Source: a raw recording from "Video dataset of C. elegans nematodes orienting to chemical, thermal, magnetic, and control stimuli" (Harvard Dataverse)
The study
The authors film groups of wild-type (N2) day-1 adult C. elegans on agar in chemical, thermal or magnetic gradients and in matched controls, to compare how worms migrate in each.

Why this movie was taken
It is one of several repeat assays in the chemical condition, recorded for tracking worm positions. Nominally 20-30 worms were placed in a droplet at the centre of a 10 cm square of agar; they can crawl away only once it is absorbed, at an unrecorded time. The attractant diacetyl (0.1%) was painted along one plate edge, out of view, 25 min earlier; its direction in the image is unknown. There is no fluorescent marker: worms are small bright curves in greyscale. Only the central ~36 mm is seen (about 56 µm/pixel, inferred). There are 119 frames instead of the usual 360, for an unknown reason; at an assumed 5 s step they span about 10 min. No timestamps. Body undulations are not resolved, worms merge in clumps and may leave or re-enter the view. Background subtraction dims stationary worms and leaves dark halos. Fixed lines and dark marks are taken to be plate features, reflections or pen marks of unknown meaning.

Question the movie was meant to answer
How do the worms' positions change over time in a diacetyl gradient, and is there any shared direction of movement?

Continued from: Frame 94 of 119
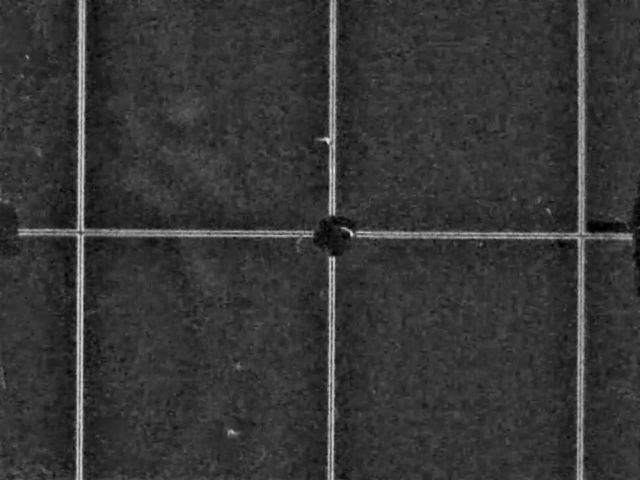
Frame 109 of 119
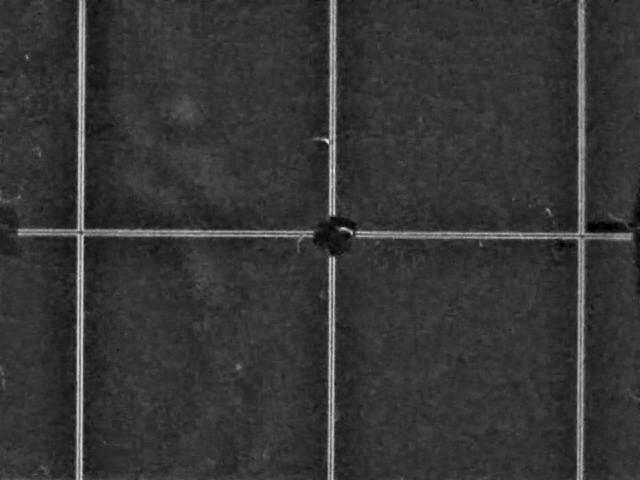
The last roaming worm leaves, so only two animals that hardly travel remain in view at the end, and neither can report a gradient. The lower worm runs lengthwise about 2.5 mm in 15 s (assumed timing) and reaches the view edge, where it lingers with part of its body showing. It then turns and runs nearly 4 mm toward the central vertical line, in the direction of the clump's side, within about 20 s before leaving. An AWA-guided turn could cause that shift, but this one animal had just roamed into the opposite side, and chance reorientation fits equally well. Soon afterwards a worm shows briefly at the far edge of view on the clump's side, so some animals are still moving just outside the field.

The worm beside the vertical line only flexes, while the one on the central mark bends into a hook and re-arches in place. Their muscles bend the body without producing useful forward waves. Off food, adults usually keep exploring, so injury or poor traction is more likely than odour-induced pausing.

No departed worm clearly returns to stay. Those that left on the clump's side may have been held near odour, or may simply have dispersed.

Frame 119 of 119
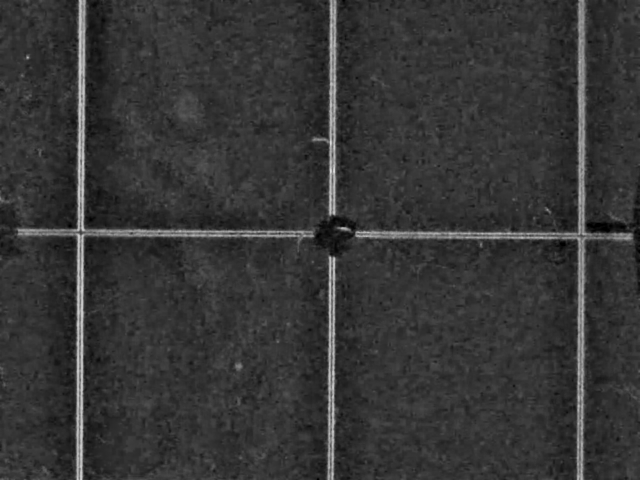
The assay ends with two worms flexing without travelling and no other clear animal in view. Over about 50 s (assumed timing), the worm beside the central vertical line changes its bend slightly but stays where it was, and the one on the central mark relaxes its hook into a straighter, still slightly bent shape. Their body-wall muscles probably still contract, but no wave carries them forward, so neither samples enough odour change over time for AWA to guide a heading. The cause, perhaps injury or poor traction, cannot be seen.

No departed worm clearly re-enters, so the population's net movement was dispersal from the release site. The movie shows a lateral drift toward the clump's side, strongest around the middle departures, but with opposing runs, brief turnbacks and a starting excess on that side. A diacetyl bias remains possible; showing it would require the source direction, off-view tracks and matched controls.

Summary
*C. elegans* probably finds diacetyl by biased search: in other work, AWA senses odour through ODR-10 (PMC6894930), and interneurons prolong runs up-gradient, promote turns down-gradient and bend paths toward the source. Here the dominant process is dispersal. Times assume 5 s per frame.

At 0 s about a dozen worms are already spread out, while others remain clumped beside the central mark. Runs reach about 0.2–0.26 mm/s, occasionally faster, broken by turns and probable reversals. The clump sheds worms until about 130 s (frame 27), some after coiling, probably in omega turns. Movement toward the clump's side is clearest around 150–165 s (frames 31–34), and by 240 s (frame 49) many of those animals have left view. From 240 to 540 s a few worms wander with repeated turns and inconsistent headings. By 590 s only two animals that flex without travelling remain. The activity of AWA and other neurons was never observed.

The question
Partly. The positions change clearly: a central cluster and scattered worms (frame 1) become a broad spread (14), the clump resolves into individuals (25–27), and the view then empties (49–119). A net heading toward the clump's side exists: averaged over automatically tracked steps, the mean lateral component of heading is about 0.2, where 1 would mean every worm going straight that way. The same measure is near zero in one no-stimulus control and about 0.3 in another diacetyl recording, though the two image orientations cannot be matched. In frames 31–34 roughly nine worms gain 2–3.6 mm that way and none runs far in opposition.

That this is odour guidance is only weakly supported. The bias lies almost entirely among worms already on the clump's side, where it is also the outward direction; worms on the opposite side show no net heading toward it. Departures were split, with at least nine tracks ending at the clump-side edge and about ten at the edge beyond the initially less populated half, some probably repeat visits. Opposing runs were frequent early (17–25), turnbacks mixed (30–49), and one worm later ran clearly against the drift (79). Off food and without stimuli, worms can also hold directed courses for tens of minutes (PMC3818405). With the source direction unknown and off-view tracks missing, diacetyl attraction is neither shown nor excluded.

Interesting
1. Departure from the clump is staggered, and two compact coils open into departing worms (25–27). Worms may reorient deeply before leaving, perhaps through omega turns. Staggered leaving is clear, but coiling as a regular step is a moderate-confidence guess. Higher-resolution filming of release, with and without odour, would test it.

2. Two animals flex but hardly travel. One probably stays on the central mark throughout, hooking and straightening as early as frames 16–19; the other stays near the central vertical line, though its identity is uncertain after a contact around frame 41. Injury, poor traction or a dwelling-like state could explain this. I am fairly sure of their low travel, not its cause. Touching them, moving them to fresh agar and filming body waves would separate these.

3. Late stragglers turn repeatedly: one crawls about 10 mm but ends about 2 mm from its start (49–64), then about 13 mm for under 1 mm of lateral gain (64–79). Straight runners may simply leave first, exposing stable individual differences, or turning may vary with internal state. The pattern is moderately secure with so few worms. Whole-plate tracking and retesting the same animals, with ODR-10 mutants included, would distinguish individuality, state and odour effects.

